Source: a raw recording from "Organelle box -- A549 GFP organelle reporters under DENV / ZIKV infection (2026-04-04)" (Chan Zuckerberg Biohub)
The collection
Live A549 human lung adenocarcinoma cells, each well carrying one GFP-tagged organelle marker, were imaged in 3D every 6 hours on an Andor Dragonfly spinning-disk confocal, either uninfected or infected with Dengue or Zika virus, one well per condition for this marker. The fields were collected to compare organelles across these conditions; this one was not chosen for what it shows.

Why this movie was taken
It is one of 8 uninfected control fields from well A4; fields of one well may overlap and are not independent replicates. Two grey panels show the same field. Left: GFP-tagged PNPLA2, a marker for lipid droplets, as a maximum projection that may not span the cells' whole depth, reduced in size, with gamma 0.7 and fixed contrast; the brightest parts can saturate. Right: label-free phase, one plane, reconstructed from brightfield. No virus was added to this well, and machine-predicted channels are not shown. Scale 0.352 µm per pixel. There are only 5 frames, at 0, 6, 12, 18 and 24 h after the first, so cells can move, divide or detach unseen between them. Bleaching, drift and focus are not corrected.

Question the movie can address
Without infection, what do the cells and the PNPLA2 signal look like over 24 h, and does either change?

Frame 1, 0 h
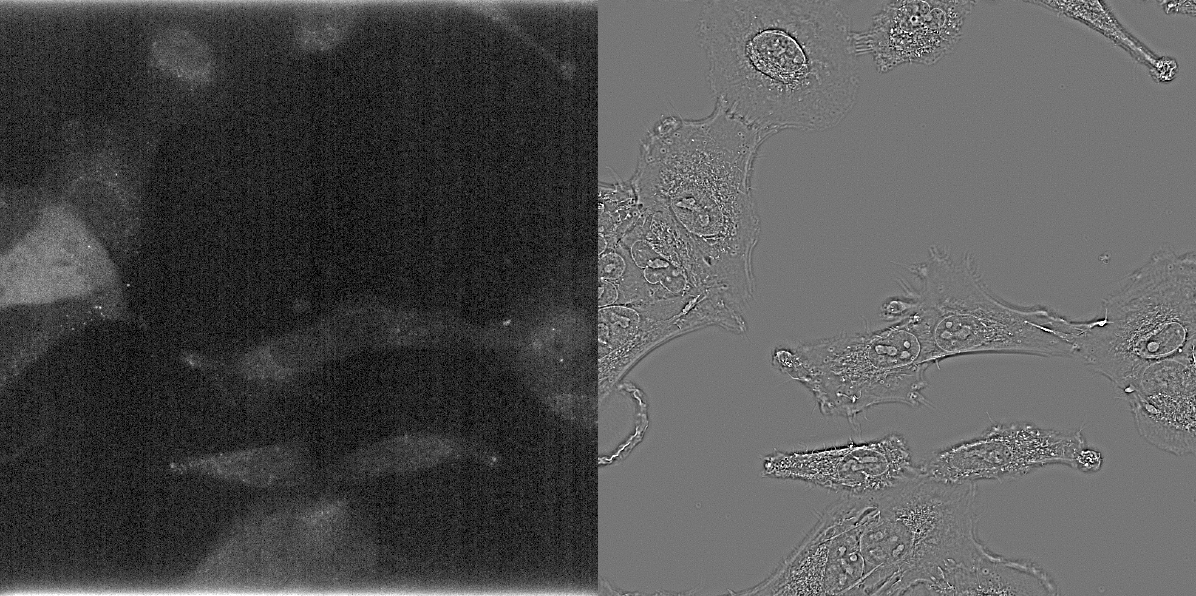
These A549 lung carcinoma cells carry GFP-tagged PNPLA2 (ATGL), the lipase that takes the first fatty acid off stored triacylglycerol. In other cells it moves between the cytosol or ER and lipid droplet surfaces, where its co-activator CGI-58 and inhibitors such as G0S2 and perilipins set its activity. The signal therefore reports where the lipase is, not how fast fat is broken down or how much is stored. With no virus added, this field asks how much cells and signal vary by themselves over a day.

The cells are now subconfluent and look healthy: small islands and stretched cells, attached and well spread, with intact nuclei, clear nucleoli and thin lamellae reaching into open substrate. Two spindle-shaped cells lie end to end with their narrow tips pointing apart, perhaps migrating daughters of a recent division.

Most cells hold PNPLA2 as a faint, diffuse pool, but part of the left-hand island is far brighter than its neighbours, so tag level probably differs from cell to cell. This bright patch spans a large nucleus and at least one smaller one at the field edge, so it may be more than one high-expressing cell. In the spread cell at the top, signal is strongest over the nucleus, through nuclear GFP or simply cell thickness. Few puncta stand out, mainly near cell edges and tapered tips; these could be lipase-coated droplets, but without a lipid dye, vesicles or autofluorescent granules remain possible.

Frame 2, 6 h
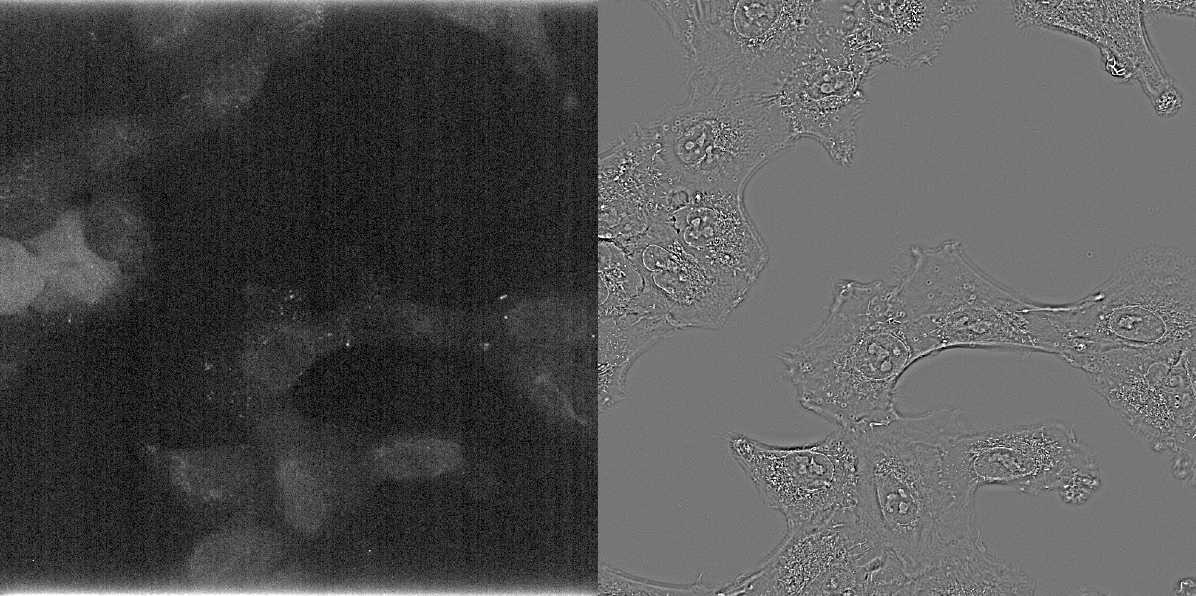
The cells are crawling, spreading and remaking contacts, turning loose islands into a more connected network. A spread cell, probably from the island below, now lies between the two spindle-shaped cells and bridges them to the pair above. The left spindle cell has broadened into a triangle, while the right one keeps its knobbed tip. The upper pair has replaced its narrow left end with a broad lamella; its smooth concave lower edge suggests contractile tension between adhesions, probably borne by actomyosin.

PNPLA2 remains mostly diffuse and faint, so this remodelling comes without obvious mass recruitment to droplets. Its signal overlies oval nuclei in several cells, most clearly in the bridging cell, though thickness could still explain that. Scattered puncta now dot the pair's thin lamellae, perhaps partly redistributed from the former tip; their identity remains uncertain. The bright patch in the left island now resolves into two adjoining cells of slightly different brightness, each over its own nucleus. Because the patch already spanned more than one nucleus at 0 h, rearrangement of overlapping bright cells explains this without a new division.

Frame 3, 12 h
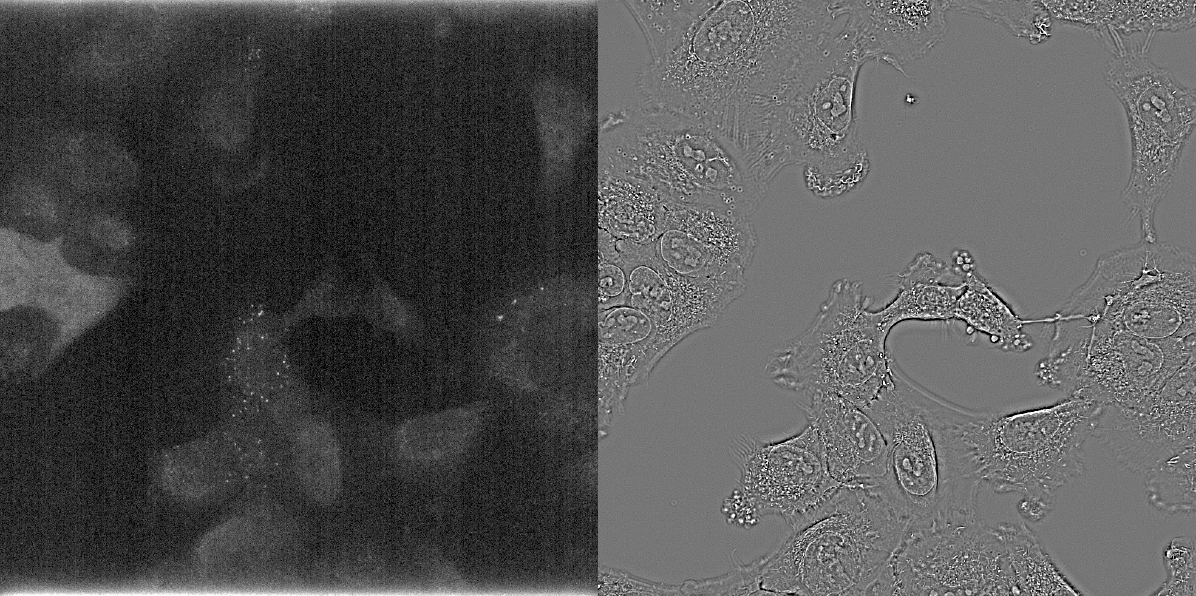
Two compact cells now abut in the narrow arch where the upper pair's right-hand cell lay spread at 6 h, probably its new daughters. A straight border separates them, each has its own nucleus, and these nuclei are much shorter than the single one seen there before (roughly 11 and 14 µm, against about 20). Clustered blebs and thin strands tethering the arch to the right-hand group fit late mitotic exit; in other cells, daughters respread along such retraction fibres [PMC7614879]. The mitosis itself fell between frames, so migration or stress-driven retraction cannot be ruled out.

PNPLA2 has become distinctly punctate in one part of the network: the pair's left cell carries about twenty sharp spots around and over its nucleus, where about ten sat mainly in its lamella at 6 h. A cell newly wedged just below carries similar but fewer spots. These two could also be daughters sharing one cell's organelles, though migration is equally possible. Lipase recruitment to small droplets would fit, as would vesicles or a better-captured depth. Other cells, including the arch pair, stay diffuse, so this is cell-to-cell variation without virus, not a population shift.

Meanwhile the right spindle cell has spread to meet the right-hand group, and a stretched cell reaches it from above. The left island's bright patch still covers two nuclei, while a dim neighbour's nucleus indents it.

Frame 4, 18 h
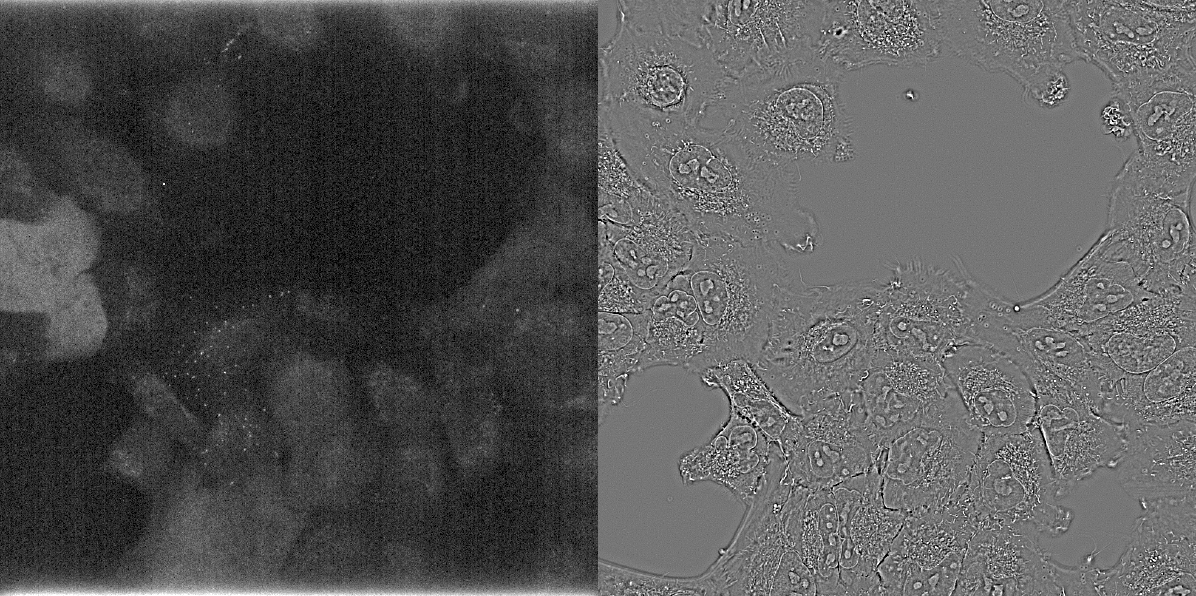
The cells have extended the network into a broad sheet by spreading and probably proliferating; they now cover about three quarters of the field, up from just over half at 12 h. The opening beneath the arch is filled with cells. The two compact, blebbing cells of the arch no longer stand out, and spread cells occupy their place, one with a broad lamella fringed by fine fibres. This is what daughters respreading after division would do, though their paths were not followed. Smooth concave margins around the remaining gaps suggest contractile tension. More nuclei now crowd the lower half, and two small, compact cells pressed together at the lower-left gap could be another recent pair, though immigration may contribute and no mitosis was caught.

PNPLA2 puncta persist in the same neighbourhood in similar number, apparently in the same two cells, but are more scattered as those cells spread, some lying in thin lamella. This makes a momentary focus effect less likely, without proving they are droplets. Most other cells remain diffuse. The bright left patch has widened within the field, with two lobes each over its own nucleus, consistent with the two high-expressing, possibly sister cells present earlier spreading or moving further into view.

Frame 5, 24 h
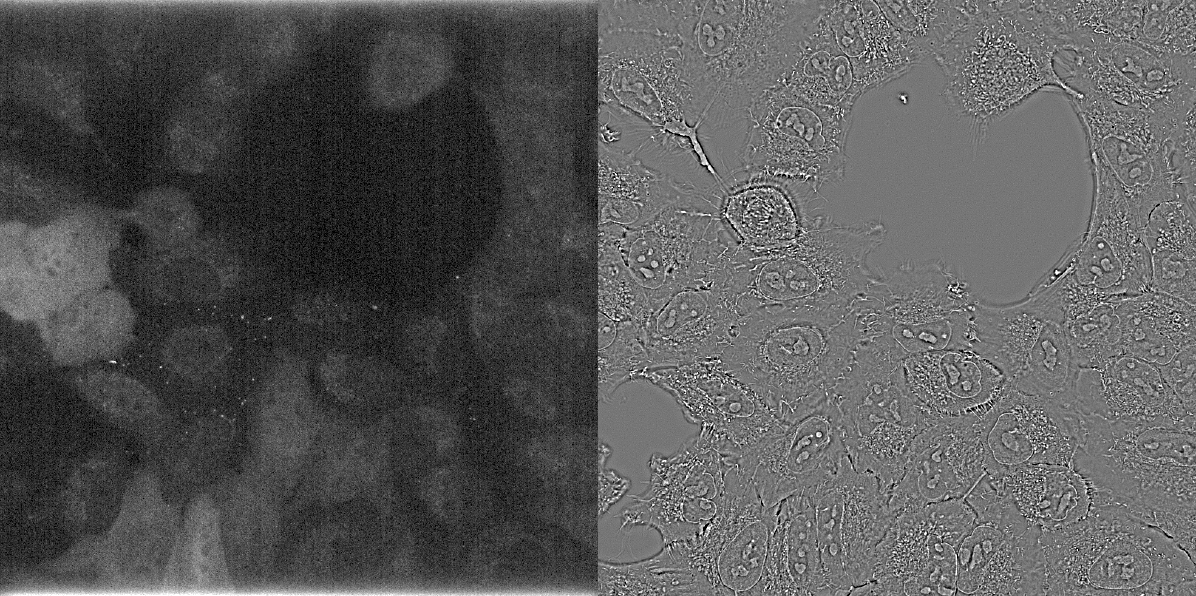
The cells keep closing the sheet by spreading and crowding into its remaining openings. The two compact cells beside the lower-left gap have parted and spread, narrowing it, as recent daughters might, though ancestry remains unproven. A thick, granular cell now bulges into the upper gap, whose smooth right margin still suggests tension. At its left edge, a cell is compact and sharply rimmed, with thin fibres attached: mitotic rounding or retraction would fit, but no condensed chromosomes are clear.

PNPLA2 puncta remain in the same neighbourhood but are fewer, by about a third, and more dispersed, so the 12 h rise neither spread through the population nor grew. Droplet loss, dilution by spreading, or depth could explain this. The two bright lobes overlie separate nuclei, and in both the signal dips over the nucleoli, favouring some nuclear GFP over thickness alone. At the lower edge, a narrow cell now shines almost as strongly as the left-hand pair, well above its neighbours; it may have narrowed and thickened, moved in or raised its tag level. Over the day, then, these uninfected cells reorganised and filled space while PNPLA2 stayed mainly diffuse, with strong cell-to-cell differences.

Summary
PNPLA2 (ATGL) begins triacylglycerol breakdown. In other cells it is found in the cytoplasm, on membranes and on droplet surfaces [PMC3198459], where partner proteins set its activity. Here it stays mainly diffuse while the uninfected A549 cells build a near-continuous sheet. At 0 h the cells form islands with open substrate between them. By 6 h they have crawled and spread into a network. At 12 h one upper-pair cell and a neighbour carry many PNPLA2 puncta, while two compact, blebbing cells, probably new daughters, form a tethered arch where one spread cell had been. By 18 h spread cells replace the arch and fill the space below it, and the puncta are spread more widely. By 24 h the puncta are fewer and the sheet is denser, though gaps remain. Cells cover about 40% of the field at first and 85% at the end, and visible cells rise from about 16 to about 40. A549 cells can double in about 22 h [PMC1368995], so division could supply most of this rise, with immigration adding to it; no mitosis was clearly caught. Attached, spread cells predominate throughout, and I see no widespread rounding or loss.

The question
Partly answered. The cells clearly change: compare open islands at 0 h with the crowded sheet at 24 h. Three other fields of this well fill in similarly. Diffuse PNPLA2 changes little: the bright left-hand patch, which spans at least two nuclei, keeps its mean display brightness within about 10%, and signal covers more of the field later mainly because more cells occupy it. A second strongly bright cell is evident at the lower edge only at 24 h. Puncta do change, rising locally at 12 h, holding in number while dispersing at 18 h and falling by 24 h, but most cells never join in, and the other three fields show no matching rise at 12 h. Thus uninfected cells can vary in density, brightness and puncta without virus. Six-hour gaps, gamma-adjusted display, possible bleaching, focus and depth effects, and fields that may overlap prevent a firm rate or well-wide conclusion. Lipolysis and fat content are not measured.

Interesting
1. Puncta cluster in two adjoining cells at 12 h and persist nearby at 18 h. This could mean droplet recruitment, perhaps shared by sisters. The clustering is clear; droplet identity and kinship are uncertain. Test with a neutral-lipid dye, perilipin co-labelling and ten-minute imaging with tracking.

2. In both bright left-hand cells at 24 h, the signal dips over nucleoli, suggesting nuclear GFP. This could be full-length PNPLA2 or a cleaved tag. I am moderately confident for these cells, less so elsewhere: two dim cells show no clear dip, and the thick cell at the upper gap also looks bright, so thickness matters. Test with optical sections, a nuclear stain, and GFP and PNPLA2 blots of nuclear fractions.

3. At 18 and 24 h, the upper gap has a smooth, concave right margin, while fringed lamellae occupy parts of its left and lower margins. Contractile cables and crawling may coexist around one gap; in other epithelia, concave edges favour purse-string closure and convex edges crawling [PMC12527913]. The shapes are clear, the forces inferred. Test with actin and myosin imaging, laser cutting, and separate myosin and Arp2/3 inhibition.

